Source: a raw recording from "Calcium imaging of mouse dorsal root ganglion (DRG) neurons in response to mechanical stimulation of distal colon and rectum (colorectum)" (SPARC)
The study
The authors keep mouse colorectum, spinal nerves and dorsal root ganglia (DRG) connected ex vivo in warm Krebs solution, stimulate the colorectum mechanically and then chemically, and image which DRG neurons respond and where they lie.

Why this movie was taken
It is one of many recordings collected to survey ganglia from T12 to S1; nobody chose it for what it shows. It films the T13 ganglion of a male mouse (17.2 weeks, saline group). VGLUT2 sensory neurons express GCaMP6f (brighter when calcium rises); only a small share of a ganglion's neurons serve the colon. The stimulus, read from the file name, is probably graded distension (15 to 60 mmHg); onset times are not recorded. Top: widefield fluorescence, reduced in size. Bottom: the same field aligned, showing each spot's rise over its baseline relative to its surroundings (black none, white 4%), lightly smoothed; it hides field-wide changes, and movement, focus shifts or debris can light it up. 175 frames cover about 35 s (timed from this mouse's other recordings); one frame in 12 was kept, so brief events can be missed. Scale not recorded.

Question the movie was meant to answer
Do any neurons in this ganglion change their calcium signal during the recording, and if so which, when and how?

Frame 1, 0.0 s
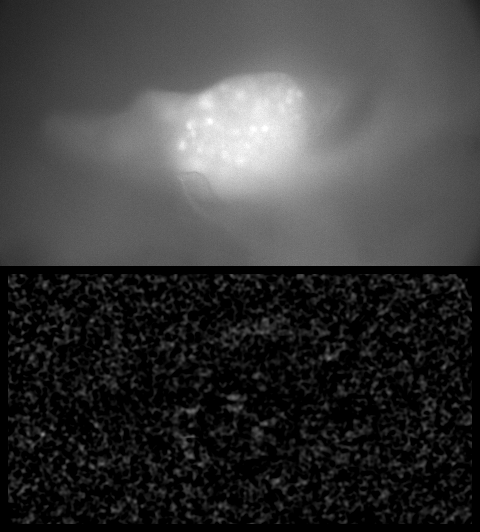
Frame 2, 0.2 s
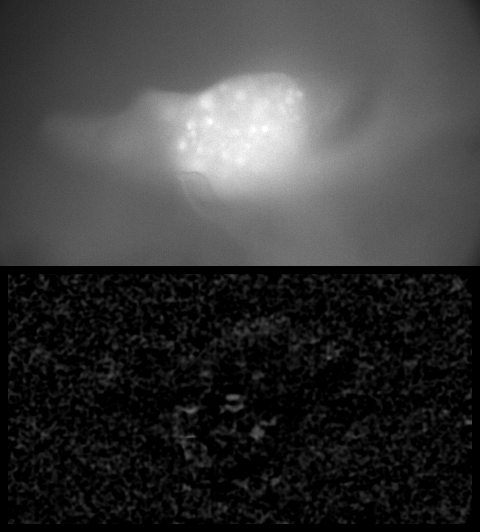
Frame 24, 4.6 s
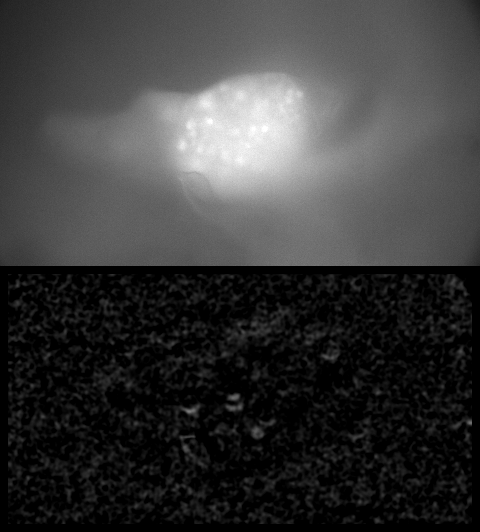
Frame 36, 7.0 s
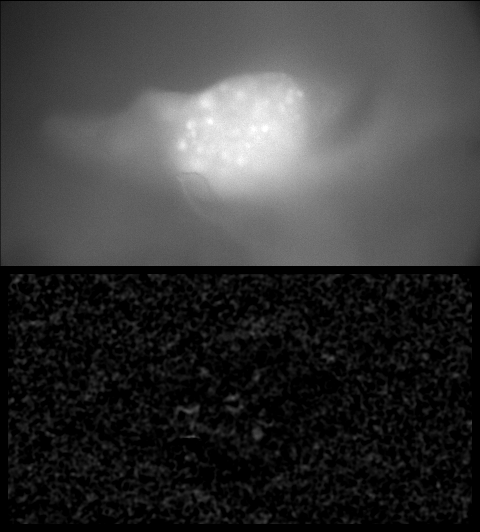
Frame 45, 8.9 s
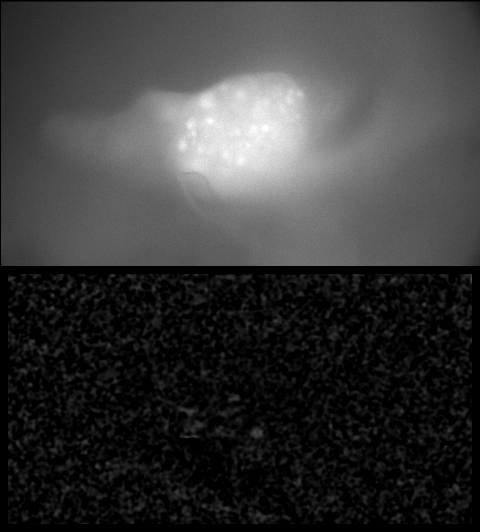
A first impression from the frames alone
One deep neuron switches between calcium states lasting seconds, out of step with the four ganglion pulls. Frames: a rounded patch is raised from the start to about 12 s, falls by 12.9-13.5 s, is barely visible at 13.9-15.9 s, returns at 16.9 s, is strongest at about 18-19 s, weakens after 22 s and is absent from 25.9 s on. It has the same place and outline in both episodes. The second rise and most of the final loss occur while the tissue is held still and the in-focus somata keep their contrast, so displacement explains it poorly. Knowledge: one spike burst gives a fast GCaMP6f rise and a decay of about a second or less, so plateaus of several seconds need sustained firing or a slow change in resting calcium. Inference: irregular ongoing firing is likeliest. Slow store release, a non-colonic afferent with its own input, or a long-latency effect of stretch are alternatives. An uninjured afferent that alternates in this way without following the probable pressure steps is not explained by the background.

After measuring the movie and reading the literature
One sensory neuron fluctuates without clear gut timing
In a living mouse ganglion still wired to the gut, one nerve cell's calcium signal rises and falls smoothly over seconds, mostly out of step with the probable gut stretches, and did so again in a second recording; whether it was firing or its calcium drifted for another reason was not tested.

Three tests that the cause needs could not be run: nerve block, an unstimulated recording, and recorded stimulus times. A fourth came out against the first reader. Irregular firing strong enough to make these plateaus should flicker more than the trace does, in 9 of 9 simulated settings; near-regular firing or no firing fits better. Video compression may hide some flicker.

What is seen is one cell. In the T13 ganglion a soma-sized spot sits about 2.9% above its surroundings for 12 s, drops to 1.9%, climbs back to 3% at about 16 s and sinks to 1.0% over some 5 s. The traces come from the fluorescence panel, not from the processed one. During three of the four periods when the tissue is held displaced, its swing exceeds all 156 control positions; in the first hold it is ordinary. Positions that recur carry different levels, so displacement does not set the signal.

The cell repeats in 2 of 2 recordings at its focal plane. In the shear recording the identical pixel is flat, rises at about 20 s, and decays with a time constant near 3 s, with nothing at the shear onset. Four recordings at other planes could not be registered well enough to test it. Three other spots wander in two of them.

Three corrections follow. There are at least three levels rather than two states. One of three main changes starts at a hold edge, which chance alone gives half the time. And 'deep' is unsupported.

Some measurements go against a cell-specific signal: a few components from control positions fit 54% of the whole trace and 85% of the smoothed rise. Slow trends fit one another easily, and the cell's amplitude stands apart, but I have not proved that this is the reason.

My best account is fairly regular ongoing firing at a drifting rate, about 55%. In this preparation calcium transients last 1.3 s and summate above 0.5 Hz. Slow calcium change without spikes is the main rival, about 28%, helped by the missing flicker and the slow decays. A delayed colonic response stays possible, about 10%, although the cell is high before the first displacement and answers none of four onsets. Dissection must cut most somatic T13 axons, so 'uninjured' is doubtful (inference).

The source passages read report evoked responses only. The nearest paper opened, PMC11017743, already reports spontaneous calcium activity in about a tenth of neurons in control mice. What remains is one well-measured instance in another preparation, cause untested.

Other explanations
1. Slow non-spiking calcium change (store release, resting drift, glia-driven). ~28%, raised after a check. For: plateau without excess flicker, ~3 s decays. Against: rises of ~1 s and the ~1 s bump are also what firing gives. Untested (no pharmacology).
2. Delayed or unusual response of a colonic afferent. ~10%. For: the first drop coincides with release of hold 1, and later changes lie in holds 2, 3 and 4. Against: high before any displacement, no onset response at 4 of 4 holds, mostly low in hold 4, shear event ~15 s after the valve-on shift. Stimulus times are unrecorded, so it cannot be ruled out.
3. Motion, focus, dust or registration artefact. ~4%. For: tiny amplitude, dust rings move, control components explain 0.54 (main) and 0.22 (shear) of the whole trace, and 0.85 and 0.76 of the smoothed within-hold trace (controls' median 0.42 and 0.19); wider filters gave 0.73 and 0.43. Smooth trends and filter overlap can produce such fits, but I did not prove that. Against: round, same pixel in two movies, and larger than 156 of 156 controls in three holds and in the shear window.
4. Drifting debris, blood cell or non-neuronal cell. ~3%. Against: fixed in tissue, reversible, recurs.

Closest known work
Nearest: PMC11017743 (opened): in vivo GCaMP6s in mouse L4 DRG; spontaneous calcium transients, 91.9% blocked by nerve lidocaine in CFA mice; 10.2% of neurons predicted active in controls (saline group 7.9%). Same: unstimulated fluctuation in some neurons of control mice. Differs: in vivo, somatic ganglion, lidocaine test. Left as new: only this instance, one T13 neuron ex vivo with smooth seconds-long levels in two recordings.
PMC7991386 (opened): same preparation; spike width and summation; evoked responses in passages read.
PMC6513768 (opened): lumbosacral sister study, 1-2 s recovery, summation above 0.5 Hz; no passage on spontaneous activity surfaced.
PMC12140901 (opened): clustered firing after nerve injury, never in sham; here one cell changes alone.
PMC6529466 (abstract only): rapid spontaneous activity in rat L4 DRG after acute L5 transection.

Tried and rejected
- Irregular (Poisson) firing: disfavoured in 9 of 9 simulated settings.
- Motion regression: 15%.
- Control-component regression: R2 0.73/0.43 with wide filters, 0.54/0.22 whole and 0.85/0.76 within hold with compact rings. These go against a cell-specific signal; outweighed by amplitude, not refuted.
- Stimulus-onset responses: within control spread at 4 of 4 holds and shear.
- Edge coincidence: 1 of 3 changes, chance 0.50.
- Common time course across recordings: correlation 0.20.
- Same cell in layers 1 and 2: registration poor.
- Spot in Lyr2_2: slow rise and decline, not a flash.
- Could processing have made it? The lower panel's smoothing and baseline did not: the traces come from the top panel. Registration was shared by the 156 controls. Keeping one frame in 12 (5 per s) can hide or alias brief spikes but is unlikely to make seconds-long levels; video compression may hide flicker. Signal size is diluted by widefield blur.
- Two further literature searches gave nothing closer.

